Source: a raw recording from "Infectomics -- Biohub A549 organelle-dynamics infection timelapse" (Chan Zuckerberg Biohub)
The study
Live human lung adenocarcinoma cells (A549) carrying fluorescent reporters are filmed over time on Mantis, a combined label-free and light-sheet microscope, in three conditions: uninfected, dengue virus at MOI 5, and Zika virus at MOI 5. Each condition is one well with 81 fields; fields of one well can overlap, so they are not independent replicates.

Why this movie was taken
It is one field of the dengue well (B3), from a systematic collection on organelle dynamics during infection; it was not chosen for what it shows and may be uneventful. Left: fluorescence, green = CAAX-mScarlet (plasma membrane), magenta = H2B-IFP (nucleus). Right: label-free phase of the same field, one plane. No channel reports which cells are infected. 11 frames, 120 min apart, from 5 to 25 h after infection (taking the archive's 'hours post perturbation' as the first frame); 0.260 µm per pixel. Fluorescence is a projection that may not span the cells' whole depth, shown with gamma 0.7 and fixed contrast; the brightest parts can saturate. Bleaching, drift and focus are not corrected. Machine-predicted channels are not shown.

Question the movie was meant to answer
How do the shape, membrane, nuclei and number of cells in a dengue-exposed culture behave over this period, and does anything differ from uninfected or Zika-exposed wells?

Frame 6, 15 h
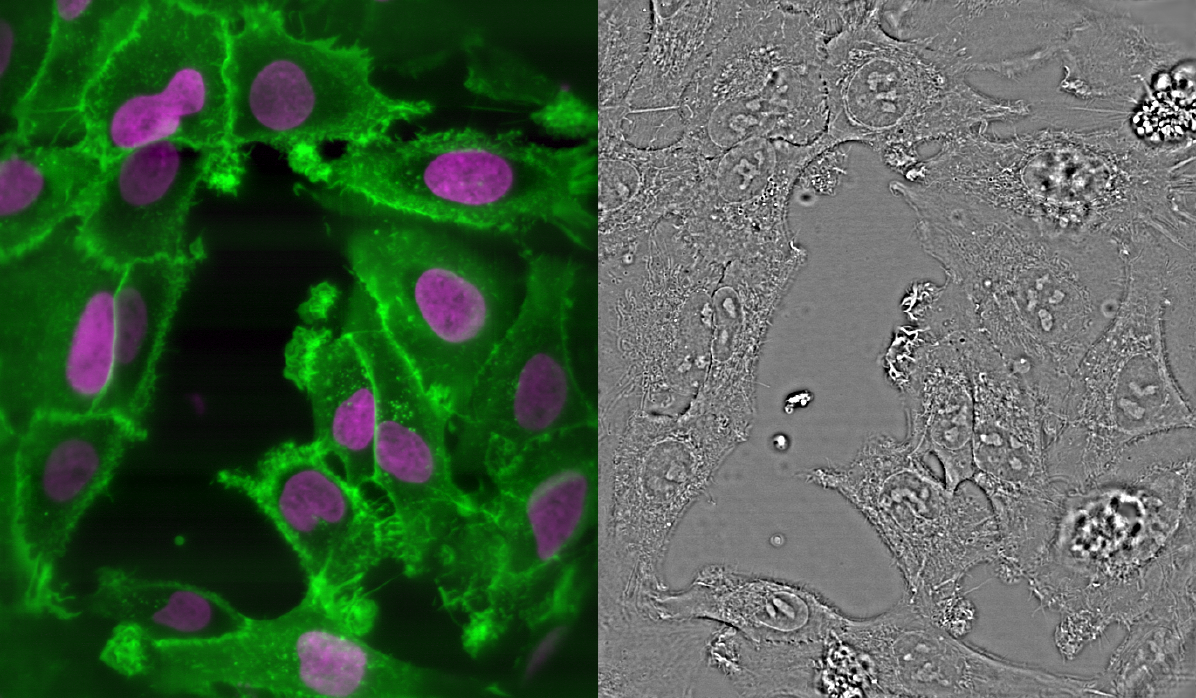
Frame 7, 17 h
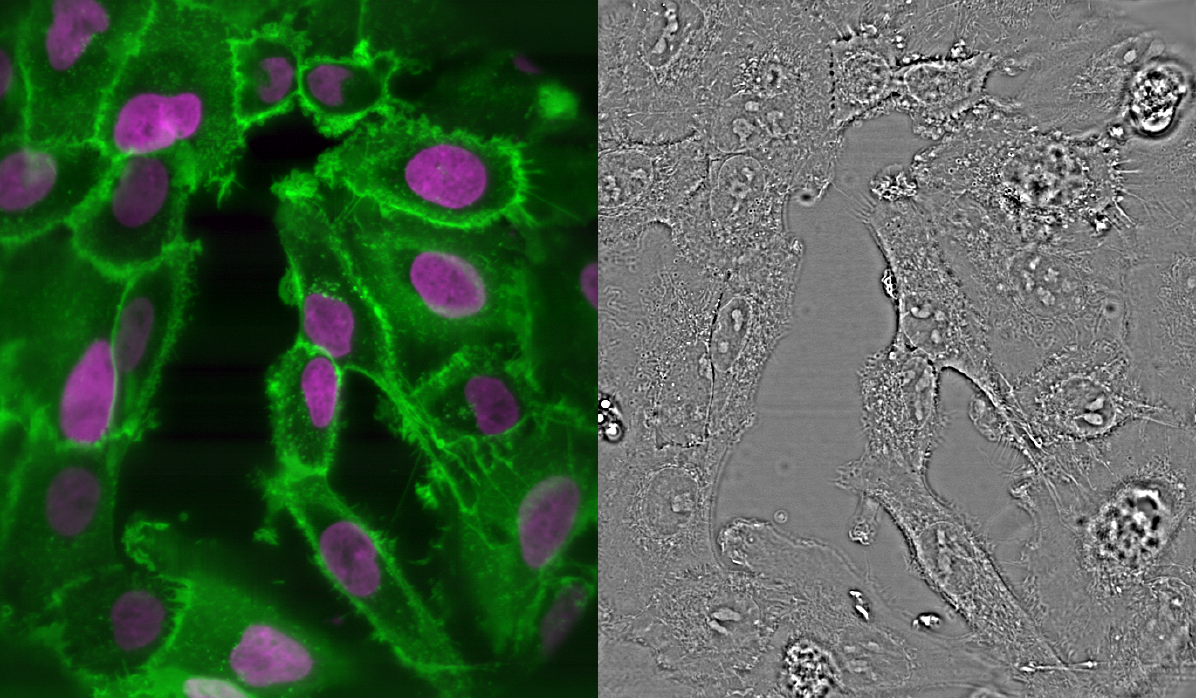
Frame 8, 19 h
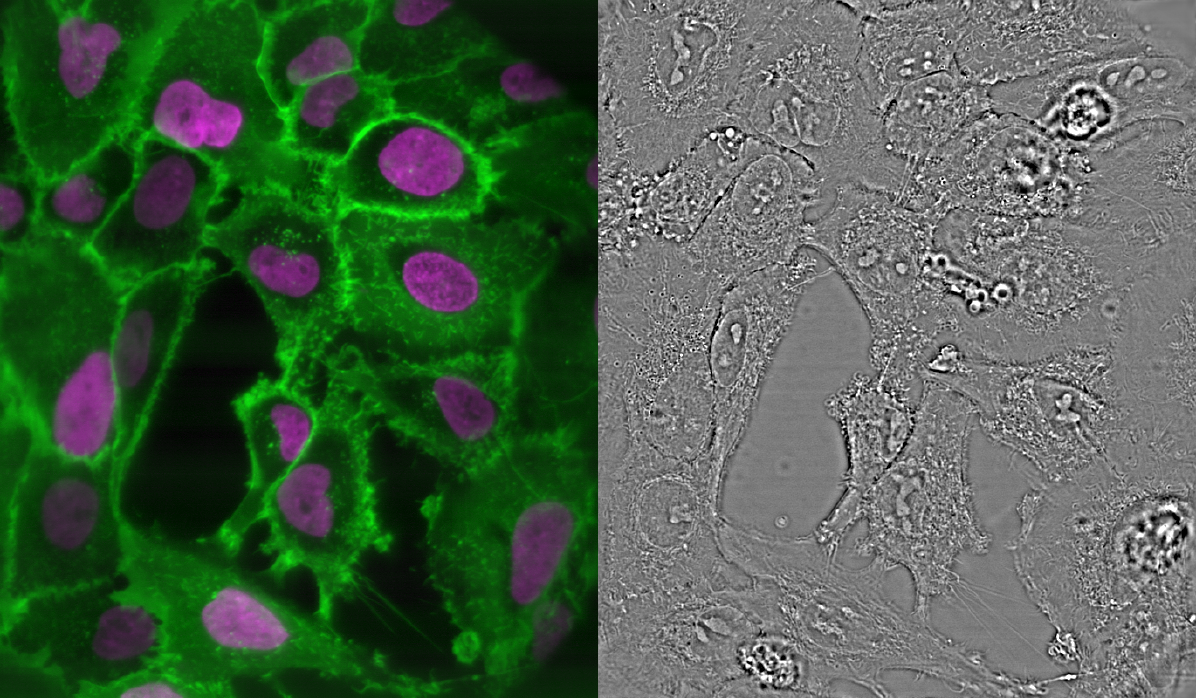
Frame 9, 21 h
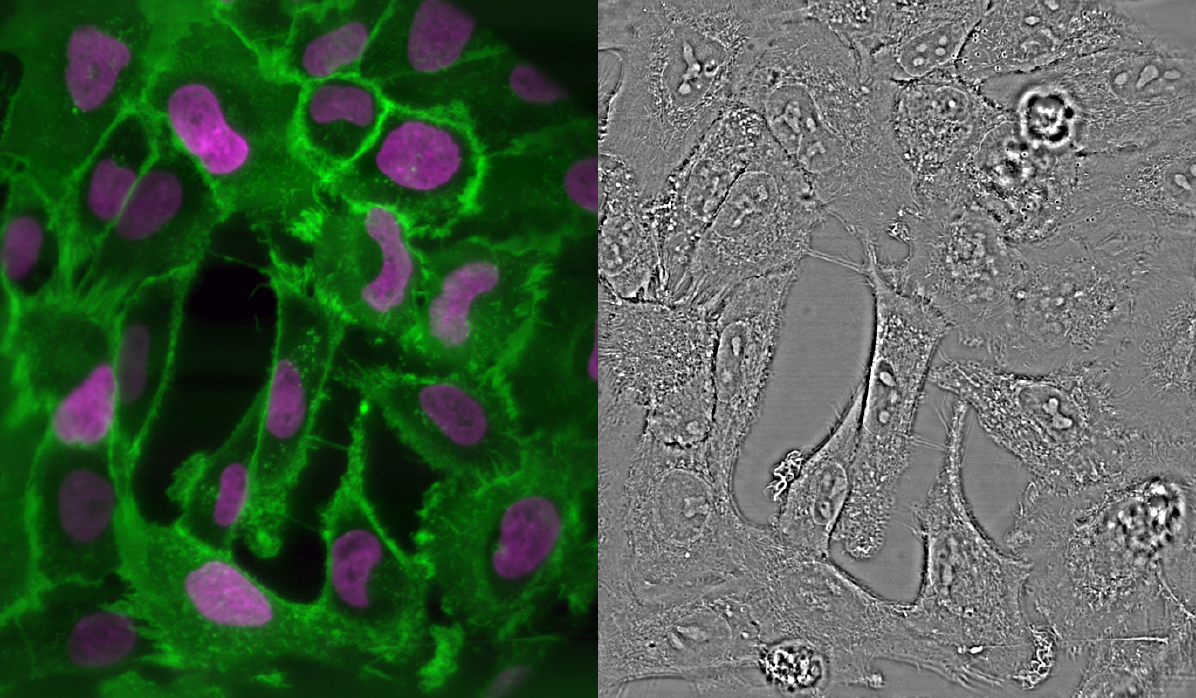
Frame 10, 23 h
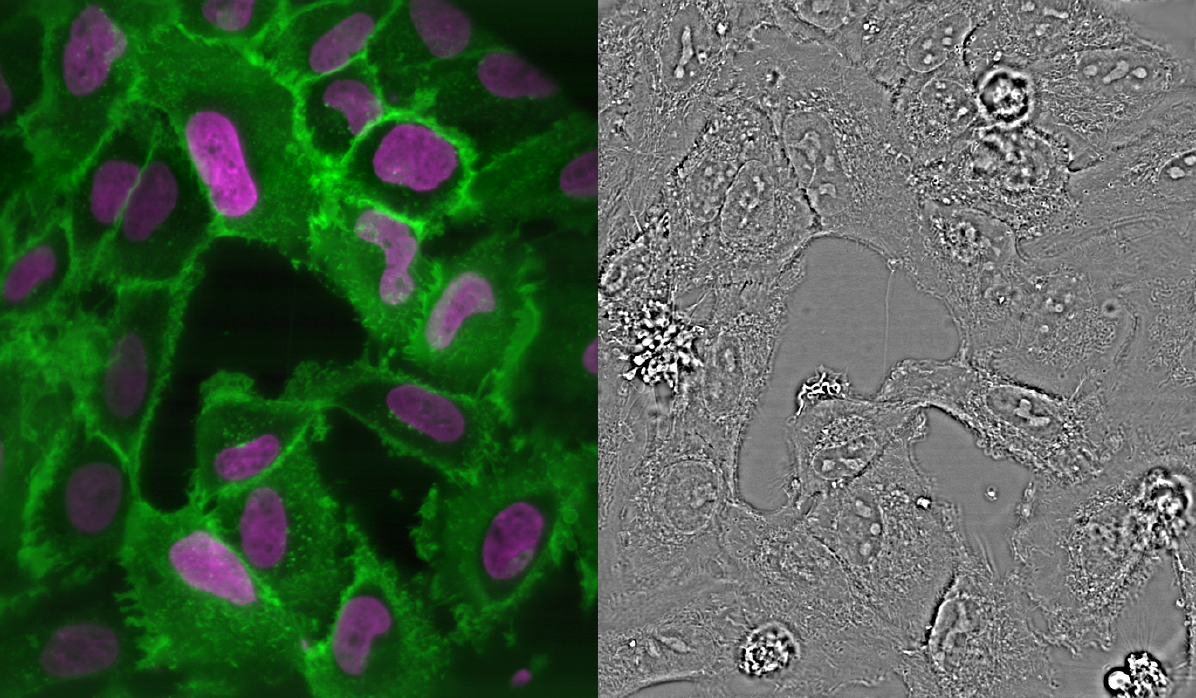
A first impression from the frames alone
A cell with a CAAX-poor perinuclear zone, bright rim and corpse material looks intact for about 8-10 h, then collapses. Frames: from about 15-17 h this cell has a large intact nucleus, a wide dark CAAX zone around it and a bright spiky rim, unlike flat neighbours with even CAAX signal. Refractile material lies over it. At 25 h its H2B is fragmented and condensed and the body is blebbed. Knowledge: a CAAX-poor zone with a bright rim can mean a thicker cell or one filled with internal organelles; flavivirus replication remodels perinuclear ER. Inference: the zone may mark a pre-death state, caused by infection, a heavy phagocytic load or poor spreading. The isolated bright cell at 5 h also had a dark zone, so it is not specific.

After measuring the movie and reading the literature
Bright-rimmed cell under neighbour's corpse later dies
One lung cell in a dengue-exposed culture had a dark zone around its nucleus and a bright edge, with a dead neighbour's remains lying over it, and died 6-8 hours after this look became continuous; none of 22 other tracks with a similar bright-edged look, two of them in uninfected wells, was matched to a death, although many could not be followed to the end.

What cannot be tested here comes first. There is no z-stack, infection marker, ER label or death reporter, and I did not measure whole-cell footprint. What the dark zone is, and why the cell died, are therefore inference.

What is seen is one cell, recorded in two overlapping fields. It has a large, H2B-rich nucleus, a visibly dark surround and a bright, spiky rim, with coarse material over its nucleus. Its rim-to-perinuclear CAAX ratio is among the top three in its frame at 13 h and from 17 to 23 h, but not at 15 h. By 25 h its chromatin is fragmented and the body blebbed. The continuous lead is 6-8 h. The phrase 'CAAX-poor' needs a limit: at 23 h its mean perinuclear signal is above most cells in the frame, and the rim is brighter still.

The material probably came from a neighbour that died in place between 9 and 11 h. A second neighbour died between 13 and 15 h. The focal death was thus the third in one small group; one group cannot show spread.

The zone most likely reflects a compact, taller cell seen through a projection that may miss its top and bottom. The projection could itself have produced the dark zone, though not the death, which phase and H2B show independently. Against this reading, the rim stays at a constant distance while the ratio rises.

The look is neither infection- nor death-specific. Uninfected, dengue and Zika fields have similar ratios. Of 10 cells with a sustained high ratio, two died, five were still tracked at 25 h and three were lost. None of 22 other bright-rim tracks was matched to a death, though many were short. Of eight deaths found by eye, three had a ratio of at least 2.5 just before. Their mean percentile, 0.76, falls to 0.69 (p=0.05, n=6) without the focal cell and an overlapped nucleus. This is post hoc. The Zika death first counted as a repeat is a dim, flat cell among bright neighbours, so the clear repeat count is zero.

Corpse material is not always fatal: one other carrier was alive at 25 h. Whether it had divided is unsettled, because H2B in the two nuclei sums to 41-45% more than in the presumed mother.

The nearest paper opened describes perinuclear ER growth during dengue infection, but nothing here links this cell to it. There is no source paper. I regard this as one well-documented, ordinary death history with an unproven warning sign.

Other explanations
1. Virus-driven perinuclear organelle expansion (about 10-15%). For: dengue-exposed well; ER expansion is published. Against: 13 tracks >=2.2 followed or found in uninfected fields, and ratio distributions alike. Untested: no infection or ER label.
2. Corpse load harmed the cell (about 10-15%). For: coarse material over it from 15 to 23 h; two adjacent deaths. Against, n=1: another cell in B_3_007004 had corpse material over or beside its nucleus from 15 to 25 h and was not dead at 25 h. Six other deaths had phase percentiles 0.22-0.78. Inside versus on top cannot be told.
3. Stalled cycle or polyploidy (about 15% as cause of death). For: large nucleus, 2-3 times median H2B, no division seen 9-23 h. Against: H2B expression varies between cells, no mitotic figure; across all nuclei the ratio correlates negatively, weakly, with nucleus area (-0.14) and H2B (-0.11).
4. Local spread of death or shared infection (about 10-15%). For: neighbours died at 9-11 and 13-15 h. Against: one cluster only.
5. Display or projection artefact as the sole source of the zone (see best explanation: the projection probably shapes it); as the source of the death, <5%, because phase and H2B both show it in two overlapping fields.
6. A drifting corpse replaced a live cell (<5%): no intact large nucleus remains nearby at f11 in either field.
The cause-of-death and zone rivals are not exclusive, so the figures need not sum to one.

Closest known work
PMC9640912 (opened at passages), the nearest paper opened: live U2OS cells with an ER-anchored dengue reporter; translocation starts about 8 h, and perinuclear ER signal rises over about 20 h in infected but not mock cells. Same: dengue, live single cells, perinuclear region, similar hours. Differs: ER label, other cell line; no CAAX zone or link to death in the passages read. What is left as new: only a single A549 history with a membrane marker.
PMC5713361 (abstract only): cytoskeletal reorganisation in apoptosis. Differs: execution phase, not hours before.
PMC5712531 (abstract only): epithelial and other non-professional phagocytes can engulf apoptotic cells. Differs: no death of the engulfing cell stated.
PMC11166935 (abstract only): label-free SARS-CoV-2 infected cells followed to death; other virus and features.

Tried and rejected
- Zone as a specific death sign: of 10 distinct cells with ratio >=2.2 in at least 3 successive frames, 2 died (focal, Zika), 5 were still tracked at 25 h (main 9; B_3_002006 173 and 198; uninfected 410; Zika 456, a dim cell), 3 tracks were lost (main 3, uninfected 337 and 369).
- Bright rim (>=0.45) with ratio >=2.2: 26 tracks, 4 of them the focal cell; 0 of the other 22 matched a death, 2 of them uninfected; many are short and overlapping fields may duplicate cells.
- Dengue-specific zone: medians 1.49-1.65 dengue, 1.52-1.64 uninfected, 1.69 Zika; 90th percentiles 2.22-2.54, 2.43-2.52, 2.62.
- Did the surviving corpse carrier divide? Unsettled. Two nuclei lie there at 25 h, but their summed H2B exceeds the mother's: 819+644 vs 1,010 in B_3_007004, 506+518 vs 724 in main. Mean intensity (0.33, 0.26 vs 0.29) fits daughters better than the neighbour (0.15). If one is that neighbour, the second 25 h death in the field would be misassigned and the deaths number 7.
- B_3_002006 track 158 reached 3.6 at f6, when a condensed, prophase-like nucleus is seen; it was 1.92 before death, so the peak is not pre-death evidence.
- Automatic tracking as a death counter: most mid-field ends are linking failures.
- Death rates by well: 6 dengue, 2 Zika, none noticed in two uninfected fields; not a rate (one well each, hand search, not blind).
- The ratio is inflated by bright neighbours and dim cells (overlapped nucleus at main f3, 4.4).

